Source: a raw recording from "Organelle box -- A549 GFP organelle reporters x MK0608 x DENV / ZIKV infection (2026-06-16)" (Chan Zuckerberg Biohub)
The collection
Live human lung adenocarcinoma A549 cells, each well with one GFP organelle marker and one mCherry virus reporter, infected or not, with MK-0608 (an inhibitor of viral genome replication) or its solvent DMSO. With this marker there are 16 fields of this condition, 16 of dengue with DMSO, and 9 and 8 uninfected fields with DMSO and MK-0608. Fields of one well may overlap and are not independent replicates.

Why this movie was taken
It is one field of the dengue plus MK-0608 (30 uM) arm, not chosen for what it shows. Top left: GFP-SEC61B (endoplasmic reticulum). Top right: label-free phase, one plane. Bottom left: mCherry pAL40, a dengue infection sensor; from general knowledge, not the record, such sensors are anchored in the endoplasmic reticulum and enter the nucleus once cut by viral protease. Bottom right: merge, GFP green, mCherry magenta. Four frames, 0, 6, 12 and 18 h after the first; filming began a few hours after virus was added, dose not given. 0.353 µm per pixel. GFP is a maximum projection that may miss part of the cell depth; gamma is 0.7, bright parts can saturate, and bleaching, drift and focus are uncorrected. Cells can move, divide or detach unseen between frames.

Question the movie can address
In dengue-exposed cells given MK-0608, what do the sensor's location, the endoplasmic reticulum marker and the cells do over 18 h, if anything changes?

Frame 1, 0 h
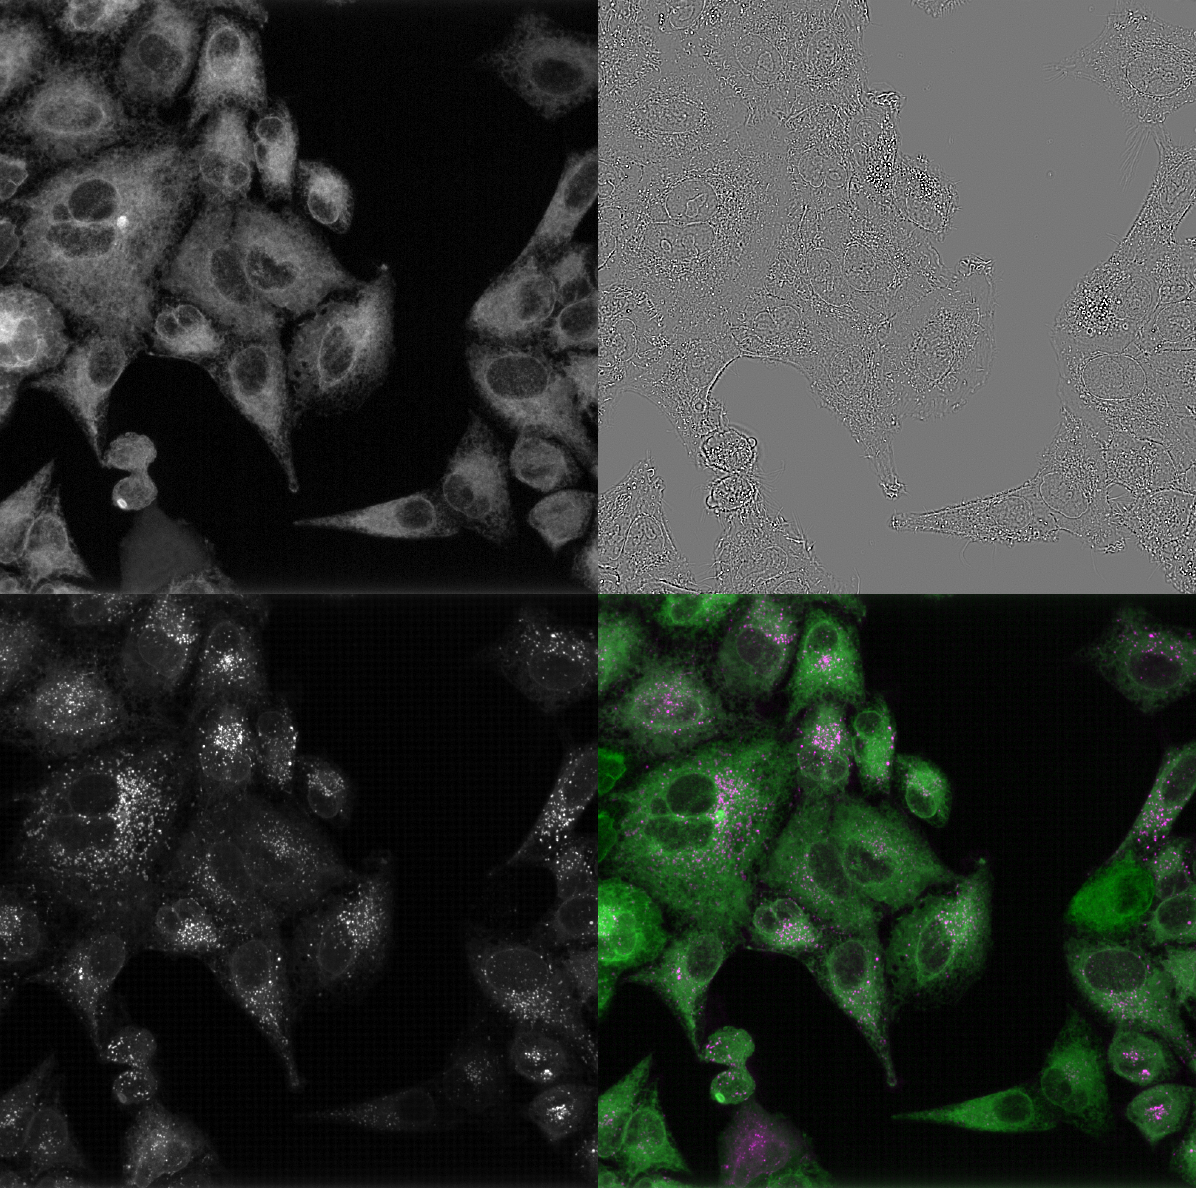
These A549 lung epithelial cells carry a tagged subunit of the Sec61 translocon, the channel through which new proteins enter the endoplasmic reticulum (ER). Dengue depends on this membrane: its RNA is translated there into one polyprotein, which host proteases and the viral NS2B-NS3 protease cut, and it remodels ER membrane into replication sites. MK-0608, a nucleoside analogue, is known to block viral RNA synthesis, not entry or translation of incoming genomes, so a little protease could still be made. The sensor asks whether enough accumulates to free mCherry into nuclei.

At this point the cells show no clear sign of that. SEC61B marks a fine cytoplasmic network and the nuclear envelope around dark nuclei, as in an ordinary ER. Sensor signal is faint over the cytoplasm and nuclear rims, and strongest in puncta clustered beside many nuclei; these are probably mCherry collecting in lysosomes, where it resists degradation, rather than viral structures. Nuclei stay mostly dark, which fits uninfected, early or drug-blocked cells alike. Expression varies: one cell has abundant SEC61B but little sensor, another the reverse. Most cells are spread, one large cell seems multinucleate with a bright SEC61B focus beside its nuclei, and two rounded neighbours may be recent daughters.

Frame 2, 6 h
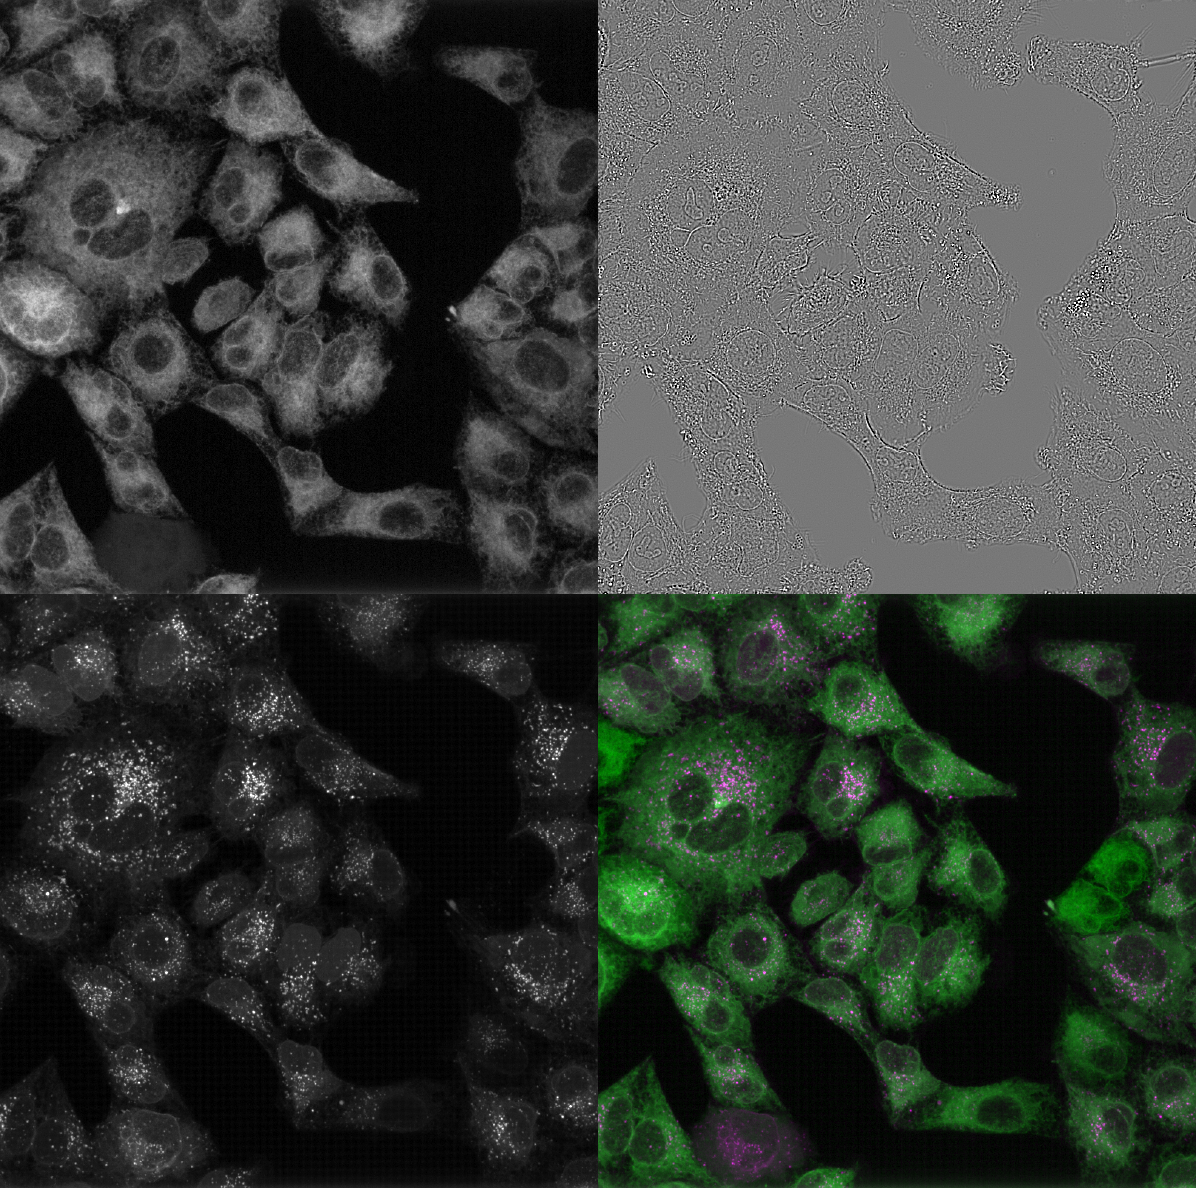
The cells keep moving and probably dividing, while the sensor has not yet clearly left the ER. Faint, even mCherry lies over some nuclei, including a neighbouring pair in the central cluster and a group at the upper edge of the sheet, but it is at most about 1.5 times the level in the surrounding cytoplasm. Nuclei in an uninfected MK-0608 field at the same hour span the same range, so this haze is not evidence of cleavage: out-of-focus cytoplasm in thicker cells or protease-independent mCherry fragments would give it too. A little NS2B-NS3 made from incoming genomes, whose translation MK-0608 should not stop, could be hidden beneath it. Most nuclei, including those of the large multinucleate cell, remain dim, and the puncta persist, as they do without virus.

SEC61B still outlines a fine network and intact nuclear envelopes, without clear new ER clumping. The multinucleate cell keeps its bright juxtanuclear focus. Where one SEC61B-rich, sensor-poor cell lay, two now sit together, probably daughters, and the two rounded neighbours have apparently spread. Smaller cells occupy the centre, through division, migration or both, so the sheet looks viable.

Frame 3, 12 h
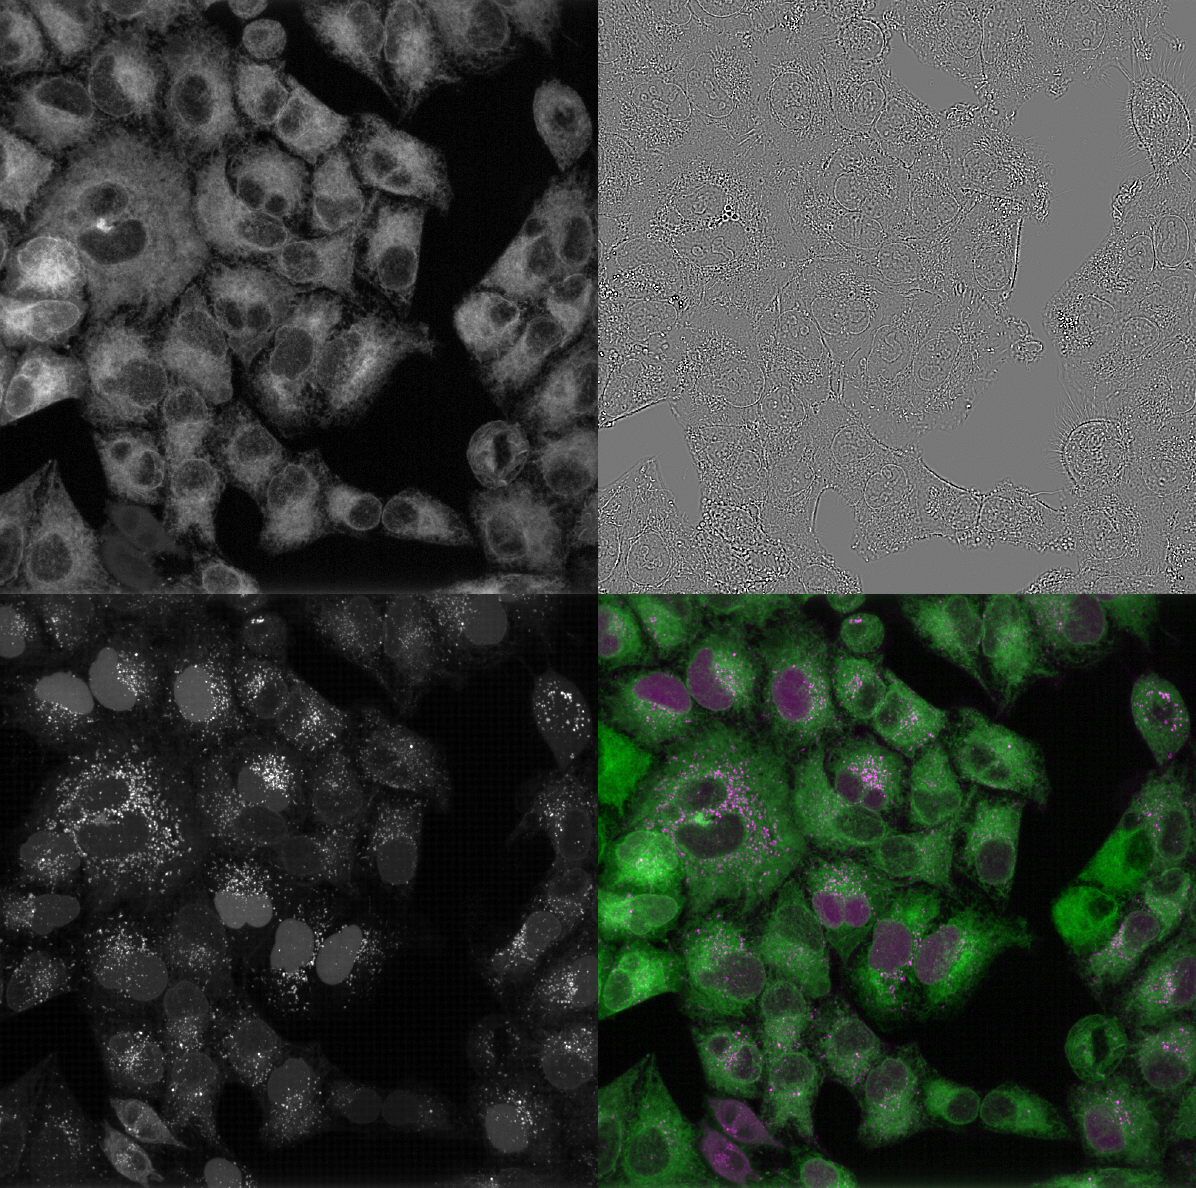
Dengue protease is now probably cutting the sensor in a subset of cells. The neighbouring pair in the central cluster, faint at 6 h, now has nuclei evenly filled with mCherry and brighter than the surrounding cytoplasm, as do a nearby cell with a lobed nucleus and three cells near the upper edge. This contrast argues against out-of-focus cytoplasm. Freed mCherry can accumulate, so low NS2B-NS3 from incoming genomes might suffice; replication escaping MK-0608 would look the same, and this field cannot separate them. Many neighbours stay dim, including the multinucleate cell, suggesting unequal infection, protease or sensor levels.

SEC61B still forms a network and continuous nuclear rims in sensor-positive cells. It is dense beside the pair's nuclei, but it was partly so before, so this is weak evidence of viral remodelling. The sheet still proliferates: one rounded cell excludes ER from a central bar, probably its metaphase chromosomes, and the SEC61B-poor, sensor-rich cell has apparently become two.

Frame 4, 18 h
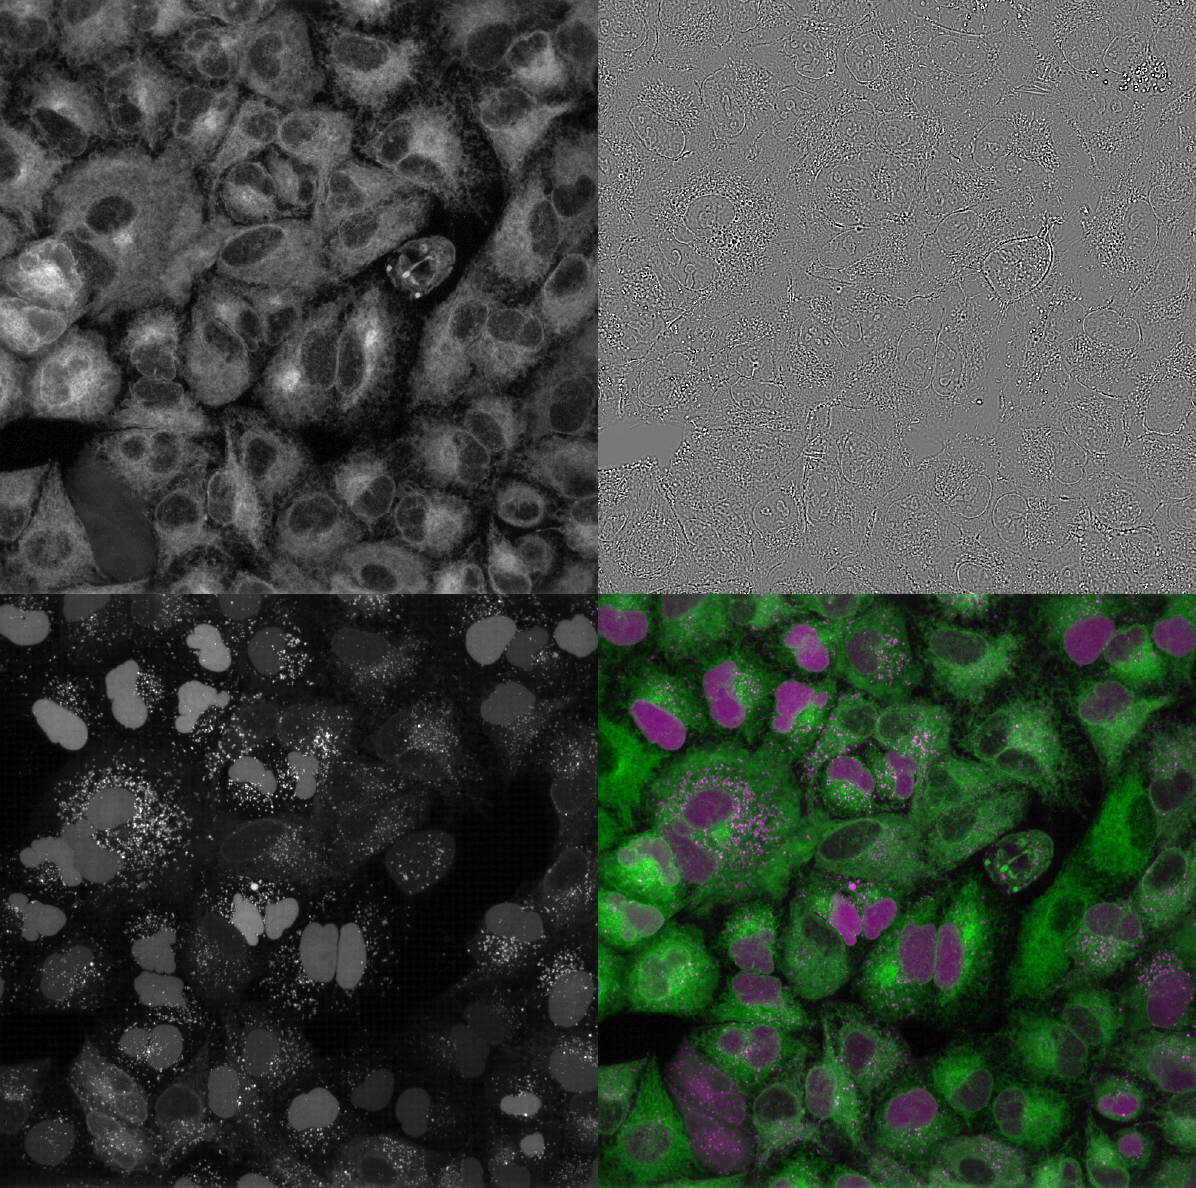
Sensor cleavage, probably by dengue protease, now reaches about half the nuclei and has advanced in those already positive. The upper-edge nuclei are nearly twice as bright while their cytoplasm has lost most of its sensor, as expected when an ER-anchored pool is cut and moves into the nucleus. Two neighbouring cells near the multinucleate cell have clearly filled nuclei, and its own nuclei, dim until now, have filled moderately. Nuclei in the uninfected fields examined, with or without MK-0608, do not fill this way, which ties the change to virus. Two dengue fields with DMSO already had more filled nuclei at 12 h than this field has now, so MK-0608 probably delays the response without abolishing it. Slow accumulation from incoming genomes or replication escaping the drug could each explain the rest.

In the central pair, SEC61B has condensed into compact masses beside the nuclei, and it also brightens in the indentations of several other positive nuclei. Dengue cells with DMSO show larger masses in most cells and uninfected cells rarely do, so this is probably early viral ER remodelling; Zika likewise concentrates ER beside the nucleus [PMC10754076]. Lobed nuclei alone say less, because uninfected cells have them too.

The sheet has nearly closed its gaps through spreading and probably division. One rounded cell has SEC61B gathered into bright clumps and strands around dark spaces; it may be dying or mitotic. Nearly half the nuclei remain dim, including those of the SEC61B-rich, sensor-poor pair, which has too little sensor to report infection.

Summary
Dengue RNA is translated at the ER, and its NS2B-NS3 protease should free mCherry from an ER-anchored sensor to enter nuclei. MK-0608 should block genome copying, not translation of incoming genomes. At 0 h nuclei were mostly dark, with sensor faint over the cytoplasm and strongest in puncta, probably lysosomal and equally present in uninfected cells. At 6 h some nuclei held faint mCherry, no more than uninfected nuclei can show. By 12 h about a quarter, including the central pair and three near the upper edge, were clearly brighter than their cytoplasm, and by 18 h about half, including those of the large multinucleate cell. The cytoplasm of strongly positive cells lost sensor as their nuclei filled, so the sensor relocated, at different times or rates in different cells. SEC61B kept its network and nuclear rims in most cells, while compact masses formed beside the central pair's nuclei, and weaker ones beside other positive nuclei, by 18 h. The sheet filled most gaps by spreading, migration and probably division, without widespread cell loss.

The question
The movie answers it partly. It clearly shows the sensor becoming nuclear in a growing subset of drug-treated cells (12 and 18 h, against 0 h), while nearly half the nuclei stay dim. One uninfected field with DMSO and one with MK-0608 showed no such filling, so it depends on virus. Two DMSO dengue fields already had more filled nuclei at 12 h than this field at 18 h, and a second field of this well resembled this one, so the drug probably delays the response. The ER marker changes modestly and locally at 18 h, in the same direction as the much larger SEC61B masses of DMSO dengue cells. Cells remain mobile and the sheet grows denser (0 to 18 h), with one abnormal rounded cell at 18 h. The movie cannot tell translation of incoming genomes from replication escaping MK-0608, or prove that viral protease did the cutting. The drug's effect rests on one well per condition; replicate wells are needed to measure it.

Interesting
1. The sensor-rich, SEC61B-poor cell apparently divides by 12 h, yet its presumed daughters at 18 h keep mostly cytoplasmic sensor, as sensor-rich uninfected cells do. Abundant sensor alone may not fill nuclei, which favours regulated cleavage elsewhere, though these two may simply be uninfected. Moderately sure; test with an uncleavable sensor and viral RNA staining.

2. Neighbouring nuclei often brighten to similar levels: the central pair at 12 and 18 h, and the two cells near the multinucleate cell at 18 h. Sisters may inherit infection or freed mCherry, or neighbours may share exposure. The pairing is visible, but kinship is a guess; frequent imaging with lineage tracking would test it.

3. Several strongly positive nuclei at 18 h are indented where SEC61B is dense, and many nuclei in DMSO dengue cells are lobed around larger masses. Condensed ER or altered cytoskeleton could press on them, but lobed nuclei existed at 0 h and occur in uninfected cells. Low confidence; measure nuclear shape against mCherry in infected and uninfected wells, and stain lamin, microtubules and double-stranded RNA.

